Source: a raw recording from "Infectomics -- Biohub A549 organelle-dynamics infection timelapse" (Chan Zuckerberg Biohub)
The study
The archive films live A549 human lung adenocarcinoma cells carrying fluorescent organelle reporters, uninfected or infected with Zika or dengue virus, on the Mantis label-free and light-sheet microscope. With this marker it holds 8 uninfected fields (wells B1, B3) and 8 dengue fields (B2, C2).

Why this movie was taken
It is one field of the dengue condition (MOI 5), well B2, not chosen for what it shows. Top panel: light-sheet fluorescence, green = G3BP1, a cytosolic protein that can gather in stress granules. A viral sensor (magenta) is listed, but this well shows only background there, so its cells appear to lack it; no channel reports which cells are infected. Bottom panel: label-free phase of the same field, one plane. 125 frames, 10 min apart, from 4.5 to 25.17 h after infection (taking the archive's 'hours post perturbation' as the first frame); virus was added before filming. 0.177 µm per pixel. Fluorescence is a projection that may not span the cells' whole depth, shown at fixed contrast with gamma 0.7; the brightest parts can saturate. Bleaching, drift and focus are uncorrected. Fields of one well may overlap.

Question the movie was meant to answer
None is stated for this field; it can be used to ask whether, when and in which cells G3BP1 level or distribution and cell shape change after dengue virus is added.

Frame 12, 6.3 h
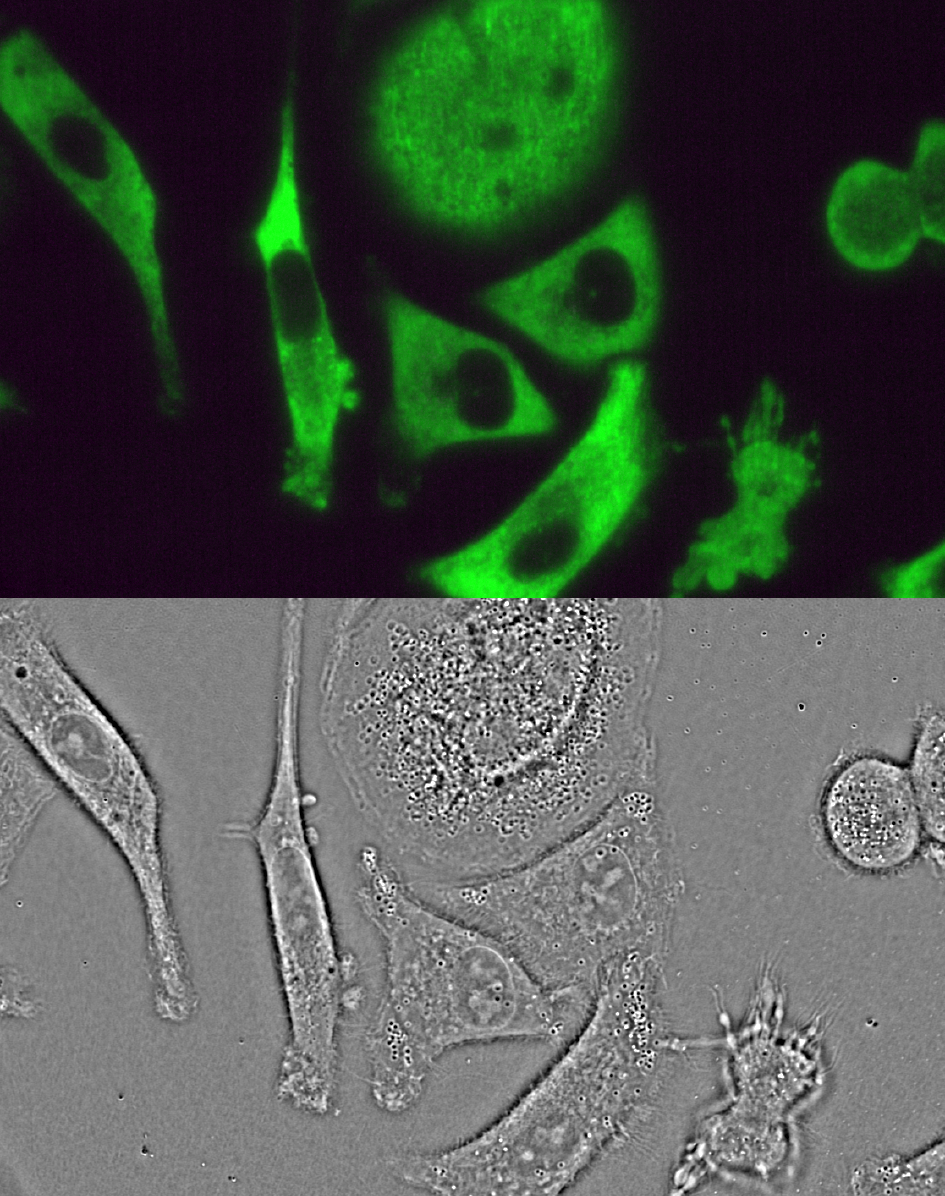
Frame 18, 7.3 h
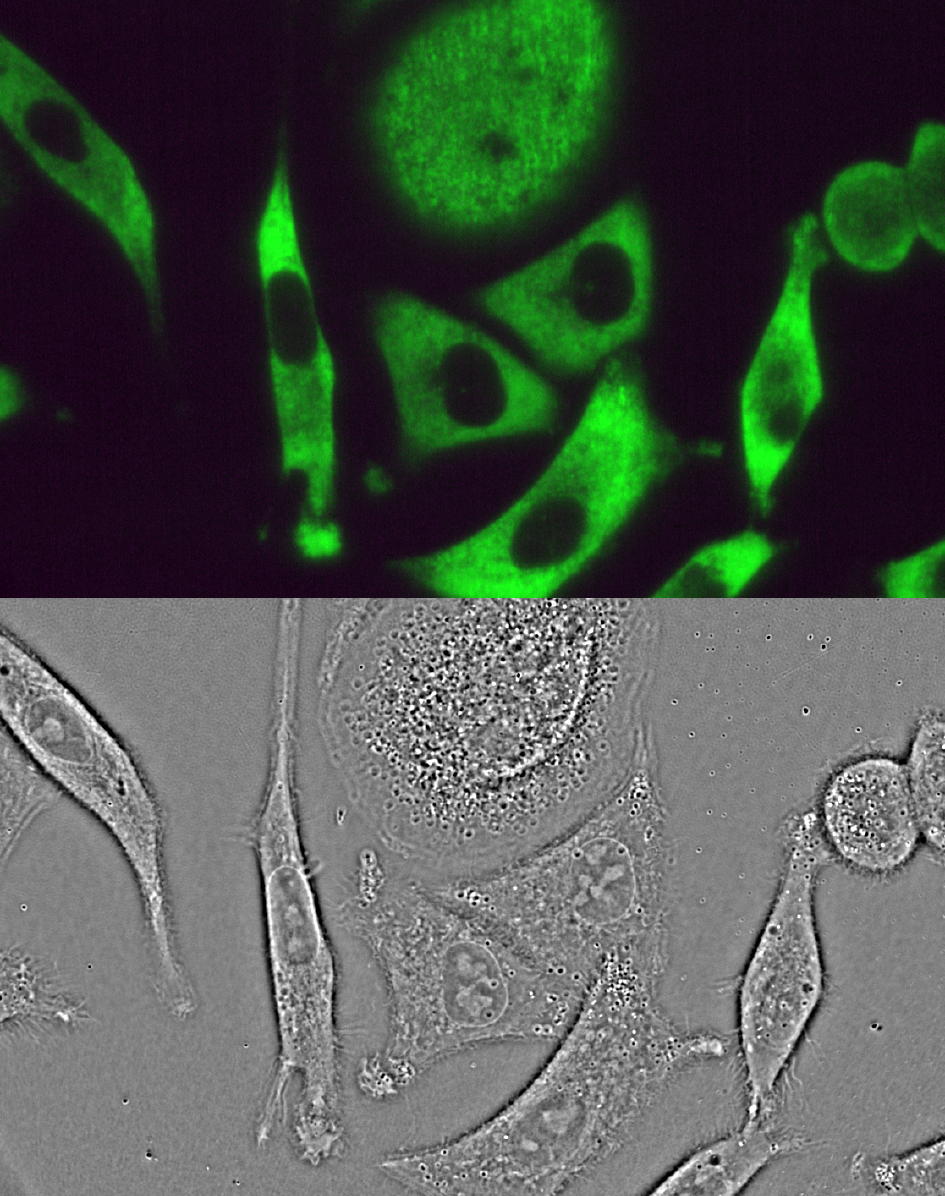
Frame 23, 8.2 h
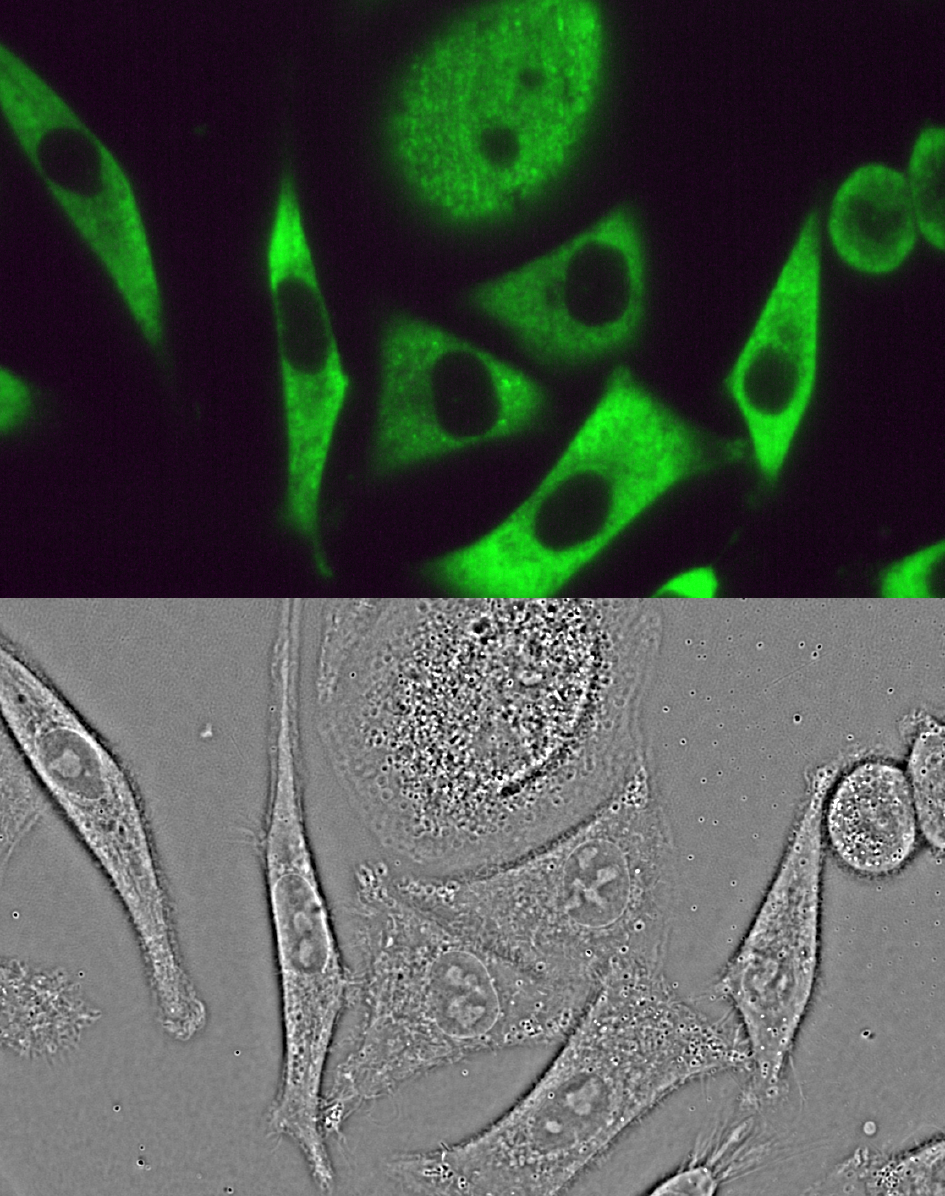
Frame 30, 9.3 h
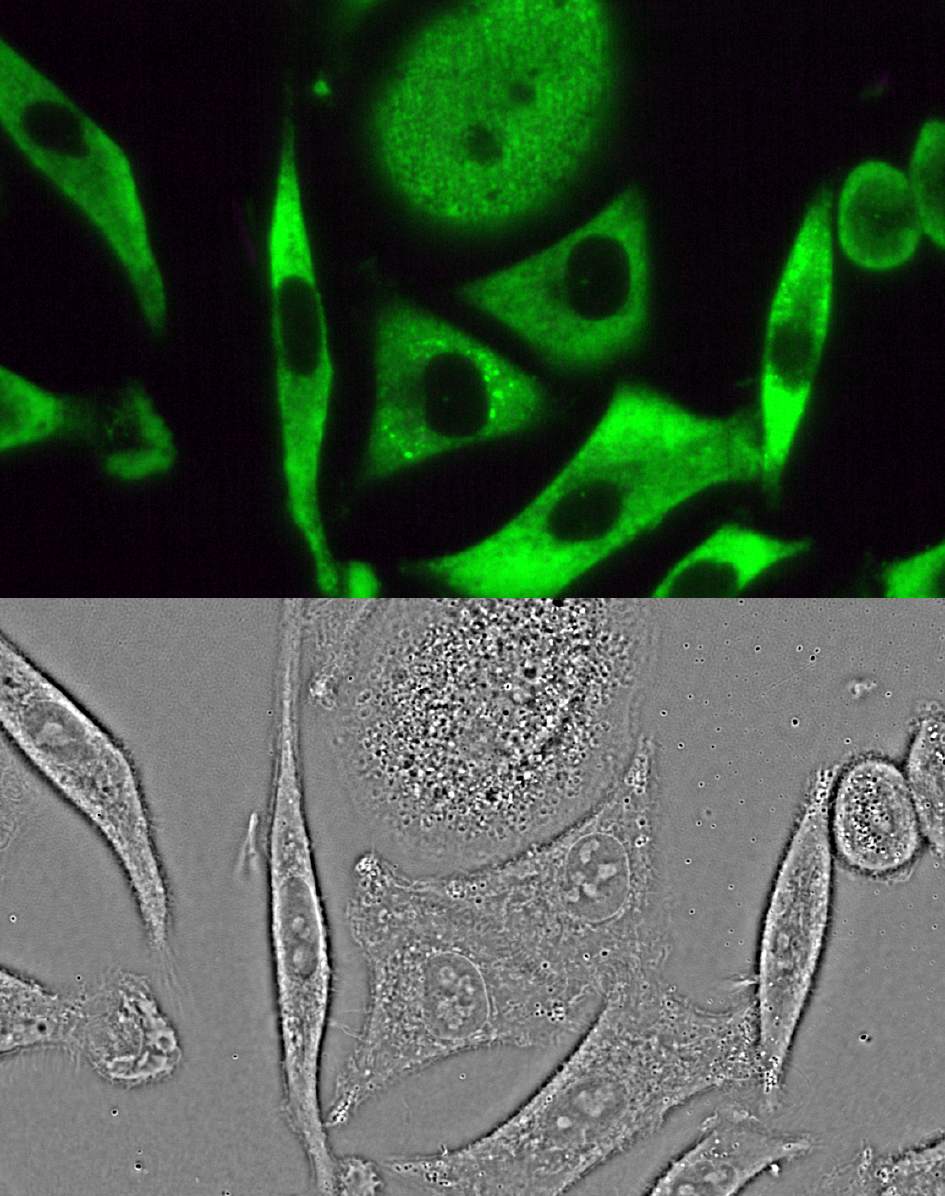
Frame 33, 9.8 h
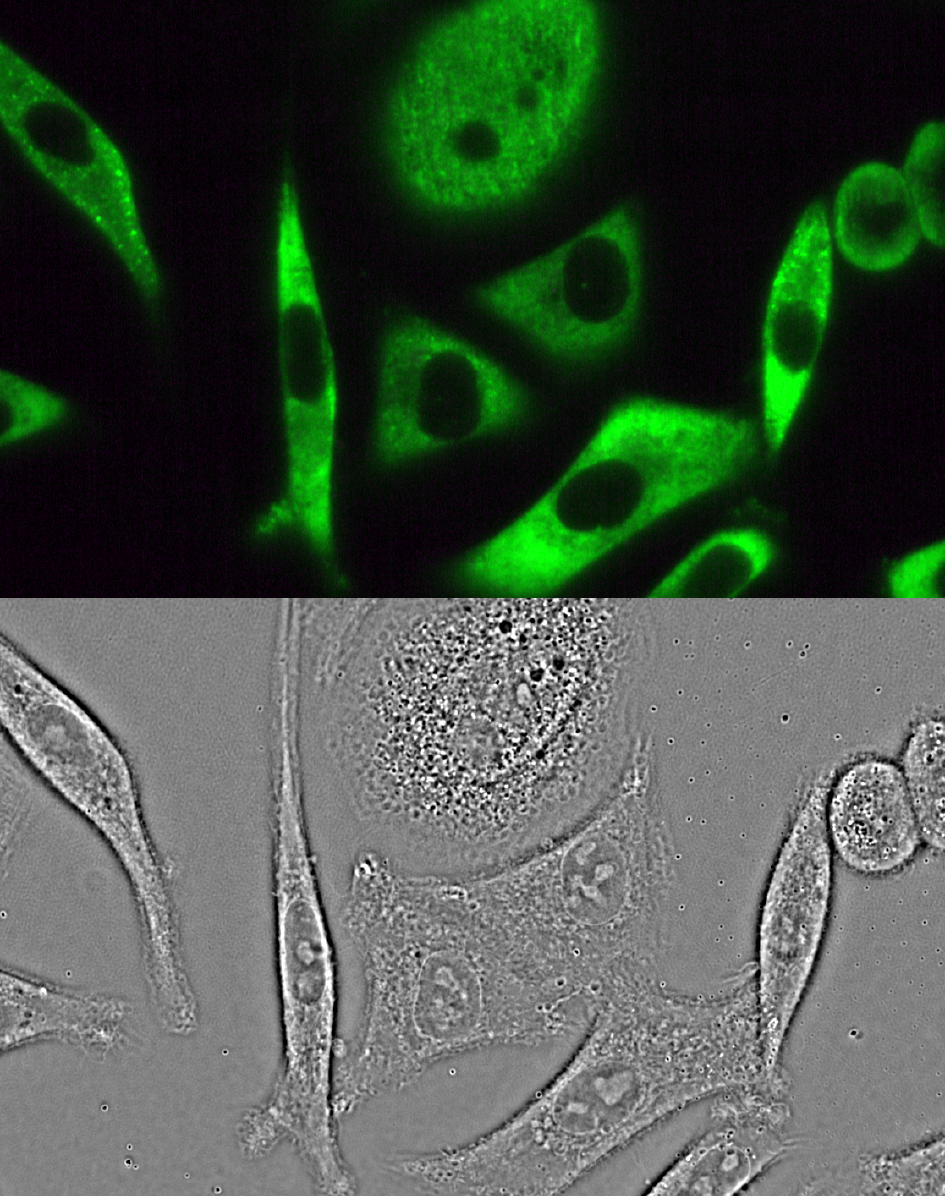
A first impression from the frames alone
Probable sister cells differ in G3BP1 granules but take the same shape and round or collapse at nearly the same time. Seen: after the 6.3 h furrow one daughter moves up and the other settles at the lower edge. The contact sheets show a cell held at that place from 6.8 h until it becomes the 'lower-edge cell', so the two are probably sisters, a link the notes do not make. The lower one makes clear granules twice (10.7 to about 14 h, and again near 18.3 h). The upper one shows only brief, doubtful puncta. At 20.3-22.7 h both are compact ovoids with bright cytoplasm and the nucleus pushed to the same end. The upper one then rounds and loses its nuclear shadow at 23.0-23.7 h, and the lower one blebs at 23.3-23.5 h. Known: sisters often share death timing through inherited protein levels. Inference: fate timing is inherited here while granule state is noisy. Alternative: both reach mitotic entry together about 17 h after birth, and one dies there.

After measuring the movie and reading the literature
True sisters, both with granules; shared death unproven
Two dengue-exposed cells that are true sisters both showed a passing episode of protein granules about an hour apart and about 17 hours after birth one rounded up and the other collapsed within roughly half an hour, but in 0 of 3 other sister pairs did the two cells end within two hours of each other, so shared death timing is not supported.

The test the claim needs, sister against random-pair death times, could not be run: deaths are few and survivors are censored at 25.2 h. The count available is against tight synchrony, 0 of 3 other sister pairs.

In the main field a cell rounds up and cleaves at 6.33 h. Its daughters stay joined by a thin bridge for about an hour. The lower daughter is seen in every frame to 39 and in sampled frames afterwards, so the two later cells are sisters.

The claimed granule difference mostly is not there. The upper daughter carries clear G3BP1 puncta at about 9.3-11.0 h, contrast rising from 0.18 to as much as 0.48. The lower follows about 1.3 h later, stronger and longer, with a weaker recurrence near 18.3 h. Timing is by eye: the contrast measure also gave highs outside visible episodes, and depth sampling alters how many puncta show, so relative strength is unsafe.

Both become compact ovoids with the nucleus at the same end. The upper nuclear shadow fades over frames 109-112 (22.5-23.0 h), though the measure failed its control on the mother and partial-depth projection of a rounding cell could contribute. The lower collapses into blebs between frames 114 and 115. Only 1 of 2 sisters was seen to die: the upper stays round, unblebbed and undivided to the end. Its mother went from flat to furrow in about 40 minutes and looked smooth, so ordinary mitosis is unlikely; early death and failed mitosis cannot be separated.

Other sisters diverge. In B2_001000 one daughter is dead by frame 106 with its sister intact at 125; in a second pair one is dead at 113 with its sister intact at 124. In C2_001001 one blebs at 105 with its sister intact at 125. These gaps of at least 2 to 3.3 h exclude half-hour synchrony as a rule, not a loose correlation. In the main field 1 of 3 non-sister deaths noted also fell within three frames of the lower sister's. The one uninfected field viewed showed no evident death or granules.

Correlated sister death times are established in drug-treated cells (PMC6299096; PMC6303304), and A549 sisters share death modality (PMC6039982). Sporadic oscillating granules in dengue-infected Huh7 cells are cited in PMC5225315. No paper accompanies the data. What remains is one tracked sister pair, both with transient granules, and an inheritance claim that failed to repeat.

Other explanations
1. Tightly inherited death timing with noisy granule state. For: this 1 pair, and sister correlation in drug-treated lines (PMC6299096, rho about 0.64). Against: 0 of 3 further pairs; the upper sister is not seen to die; both sisters form granules. About 0.08.
2. Joint mitotic entry about 17 h after birth, one dying in it. For: rounding and fading nuclear shadow in the upper cell. Against: the mother went from flat (frame 8) to furrow (12) in about 40 min and looked smooth, while the upper cell is coarse and round with no plate or furrow to frame 125; the lower keeps a nucleus at 114 and blebs at 115. Failed mitosis of the upper cell alone is not excluded without a chromatin label. About 0.1.
3. Shared local environment or infection history. Not separable; the curved cell between them survives to frame 125. About 0.1.
4. Identity swap: rejected to frame 39, unlikely later. About 0.01.
5. Projection, focus or bleaching. A rounded cell seen in a partial-depth projection could lose its nuclear shadow with the nucleus intact, and depth sampling changes how many puncta show, so the sisters' relative granule strength is unsafe. Neither makes the blebbing in phase nor the discrete puncta over many frames. About 0.01 as the whole explanation.

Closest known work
Nearest: PMC6299096 (opened, passages): HCT116 with cisplatin, sister apoptosis times correlate (rho about 0.64, 93 pairs). Same idea, far larger sample; drug not virus, no granules.
PMC6303304 (opened, passages): leukaemia cells with vincristine/daunorubicin, sister time-to-death correlated. Different cells and stress.
PMC6039982 (opened, passages): A549 with yessotoxin, sisters tend to share death modality. Same cell line; toxin, no G3BP1.
PMC5225315 (opened, passages): dengue in Huh7, no SGs by eIF3B, and it cites the group's earlier finding of few, sporadically oscillating SGs. Nearest for granules; no lineages.
PMC6613768 (not opened, search opening only): Zika and SG proteins.
Left as new: only a description of granule episodes in 3 dengue-exposed sister pairs, with no consistent offset. No general claim is left.

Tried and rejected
Window-based spot count failed to discriminate because neighbours entered the window. Two scripts failed. Ellipse-based contrast was better but has false highs, listed in the details. The nuclear-shadow measure failed its positive control on the mother and is noisy after frame 117. Rejected: 'brief, doubtful puncta' in the upper sister; replacement of the lower daughter by another cell to frame 39; ordinary mitosis of both cells. Not run: random-pair test of death or granule-onset times (too few uncensored deaths); chromatin test of mitosis against death (no label).

